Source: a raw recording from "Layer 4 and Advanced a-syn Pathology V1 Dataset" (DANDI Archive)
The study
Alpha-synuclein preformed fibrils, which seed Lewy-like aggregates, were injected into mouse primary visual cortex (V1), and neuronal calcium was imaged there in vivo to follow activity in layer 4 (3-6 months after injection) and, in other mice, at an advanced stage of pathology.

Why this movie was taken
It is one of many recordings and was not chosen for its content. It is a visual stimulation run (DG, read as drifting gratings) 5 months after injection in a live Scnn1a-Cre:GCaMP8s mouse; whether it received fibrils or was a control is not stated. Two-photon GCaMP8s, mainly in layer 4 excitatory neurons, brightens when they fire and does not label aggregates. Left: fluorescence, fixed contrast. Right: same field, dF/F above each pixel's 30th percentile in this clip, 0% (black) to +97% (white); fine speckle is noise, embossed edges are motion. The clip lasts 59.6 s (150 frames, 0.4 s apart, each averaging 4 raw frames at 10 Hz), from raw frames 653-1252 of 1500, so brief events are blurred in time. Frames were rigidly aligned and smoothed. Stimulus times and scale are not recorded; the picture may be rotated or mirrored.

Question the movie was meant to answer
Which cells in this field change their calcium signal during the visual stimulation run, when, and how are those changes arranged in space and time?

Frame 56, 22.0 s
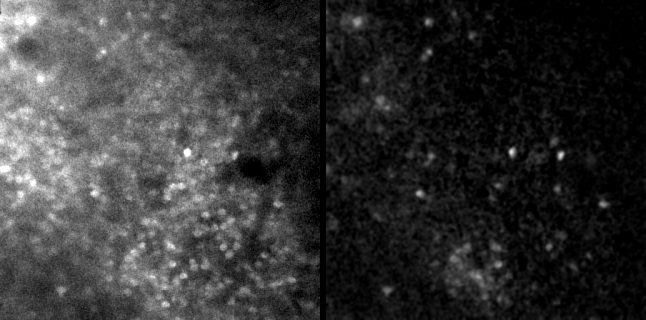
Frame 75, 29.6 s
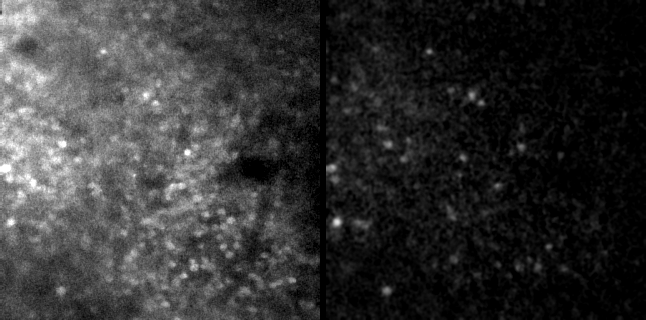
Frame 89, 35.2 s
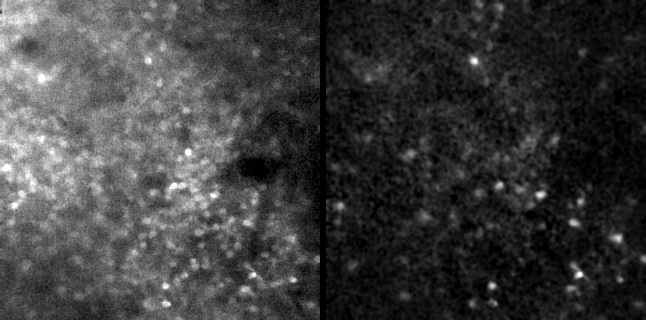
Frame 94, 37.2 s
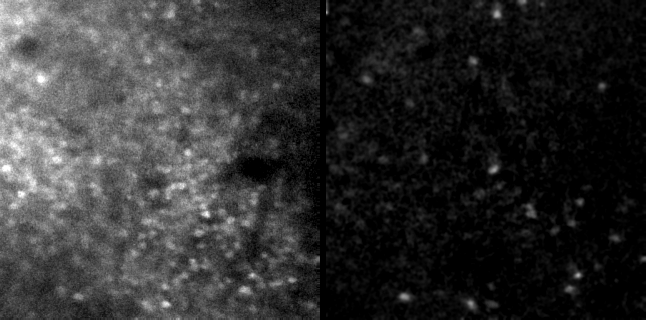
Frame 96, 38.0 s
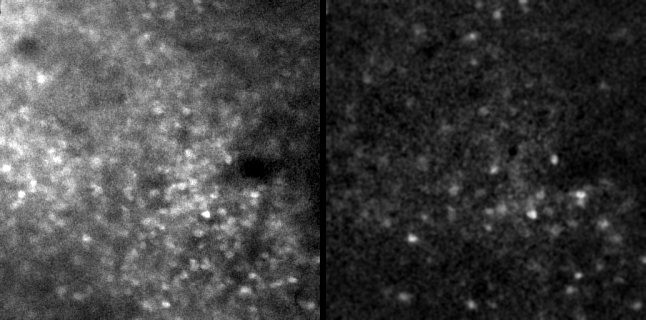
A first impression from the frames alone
The site that later looks like a dark hole in the haze appears to be a neuron active for about 10 s earlier, which then stays below its surroundings. Seen: a compact spot is raised in the sheets at 18.4, 20.4, 22.0, 25.2 and 29.6 s. At what looks like the same site, a small dark hole stands out in the haze at 38.0, 40.8, 44.0, 50.8 and 54.0 s. Note 12 described the hole without linking it to an earlier active cell. Inference: the cell had one long active state overlapping the second bout of the long-bout neuron, then a quiet state in which its soma did not follow the local neuropil. Inhibition by the later active set, offset of preferred drive, or a percentile baseline raised by its earlier activity could each explain the hole. The last is a measurement effect and must be excluded first.

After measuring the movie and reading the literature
Busy neuron goes quiet while others fire
One visual-cortex cell that was lit for most of a minute fell back to about its resting glow for some 16 seconds while other cells were active, and the movie's brightness-change display turned that single quiet spell into a dark hole.

What cannot be tested comes first. Stimulus times and a structural channel are missing, so neither tuning nor inhibition can be tested and focus cannot be settled. The one available repeat test went against a rule of opposition.

What is seen concerns one cell, once. The brightest pixel of the 18-30 s map and the darkest of the 38-54 s map are the same pixel of one soma-sized spot. The cell is not active for a single 10 s bout. It is raised from about 2.4 to 36 s, falls gradually over 30-38 s, stays low to 54.4 s and recovers in 1-2 s. Its excess over a soma-free surround goes 153, 209, 48, 187 units for 2.4-16, 18-30, 38-54 and 56-59.6 s.

It is never darker than its surroundings in raw light: 397 against about 350. The hole was made by the dF/F projection, in which the haze rose about 11% while the soma sat near a clip-based percentile, with negatives clipped. The relative gap survives other baselines (rank 1, 1 and 2 of 321 somas), so baseline choice is not the whole story. The cell was selected for this. The excerpt, 600 of 1500 raw frames, decides what looks like baseline.

Suppression is not shown. The quiet level is close to that of the first two seconds for usual neuropil weights and lower only under full subtraction, which can create false negatives (PMC5823956). Opposition is strong by one measure, 45 of 320 other somas at r < -0.5 against at most 39 under circular shifts. It drops to 29 with the frame mean removed, to 1 in uncorrected traces, and to 6 in the first half of the clip. A set chosen from the second half does not predict the cell in the first (r = -0.19).

Focal shift remains at about 20%. The worst-matching frame falls at 54.4 s, and all 13 nearest somas step opposite to the target. Against it, 140 of 321 somas do not change, onsets and falls are staggered, and the target is no more sensitive to fast image quality than other somas.

Candidate slow dips appear in 4 of 5 other movies and shallow dF/F gaps in 5 of 5, including a spontaneous run. Similar opposition was found in 0 of 8 candidates checked there. No claim is made about layer 4 cells as a group, or about synuclein.

The nearest opened paper, PMC13747320, already describes visual cortex neurons, mouse V1 included, driven above or below an elevated baseline. Negative dF/F during gratings is also known (PMC7092962). Nothing new is demonstrated; this is an ordinary example and a display caution.

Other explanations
1. Loss of preferred drive or stimulus change: a subset of the explanation, about 45%. For: run label DG, different sets active in blocks. Against: slow 8 s decline. Untested.

2. Active suppression by stimulus, arousal or the co-active set: about 15%. For: 45 of 320 opposed, quick return after set offset. Against: no fall below floor shown, held-out test failed, 6 of 320 in the first half. Untested mechanism.

3. Focal-plane shift: about 20%. For: worst-matching frame of the clip at 54.4 s (0.884) just as the cell returns; block structure at 40-54 s (0.94-0.99 within, 0.91-0.95 across); 13 of 13 nearest somas stepped opposite to the target at 54.4 s, as a local plane change could give. Against: 140 of 321 somas do not change; onsets staggered over 30-51 s and falls over 0-4.4 s; the target tracks fast image quality (0.14) and sharpness (0.28) no more than typical somas (5-95% ranges -0.13 to 0.24 and 0.04 to 0.42); sharpness is not lost at 38-54 s, though activity also raises that measure.

4. Percentile-baseline artefact alone: about 5%. Explains blackness, not the raw 518, 390, 501.

5. Vessel shadowing: under 3%; the surround brightened. Bleaching and different pixels are excluded.
The rest (about 10%) is undetermined within or outside the explanation.

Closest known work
Nearest: PMC13747320 (opened by passages). Many neurons in macaque V1/V4, and also mouse V1, have an elevated baseline, driven above it by one feature and suppressed below it by another. Same: ongoing-active visual cortex cell going up and down. Differs: identified stimuli and many neurons there; one epoch with no stimulus times here. Left as new: nothing demonstrated; only an untested possibility that the quiet spell is tied to a local opposing set.

PMC7092962 (opened): negative dF/F in mouse V1 during gratings, attributed to vessel shadowing. Differs: here the surround rises and the cell has its own active state.

PMC5823956 (opened by passages): subtracting an active surround can create negative transients. Same caution; differs in being a method paper.

PMC10774145 (opened by passages): driving V1 ensembles suppresses many other cells. Causal there, correlation here.

PMC8643497 (opened by passages): calcium imaging in a synuclein seeding model; only methods passages were seen, so no comparison of results.

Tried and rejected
- Spot and hole as different sites: rejected (same pixel).
- Lateral drift to the opposed neighbour at (47,114): rejected, residual shift <= about 0.5 px against 11 px separation.
- That neighbour contaminating the annulus: rejected, a soma-free annulus gives the same course.
- Saturation: none at the site. Duplicate frames: 0.
- Baseline error alone: rejected by raw counts and other baselines.
- Reciprocity as a repeated rule: hinted at by the first 2 s, failed held-out, 6 of 320 in the first half.
- Opposition independent of background removal: not supported, 1 of 320 in raw traces.
- Projection, averaging, excerpting: the right-panel projection against a clip percentile did make the hole. Averaging 4 frames (0.4 s) cannot make a 16 s fall, but blurs the order at 54.4 s. The 600-of-1500-frame excerpt fixes what counts as baseline and could make a common quiet state look exceptional.
- Not possible: tracing all 1500 raw frames.

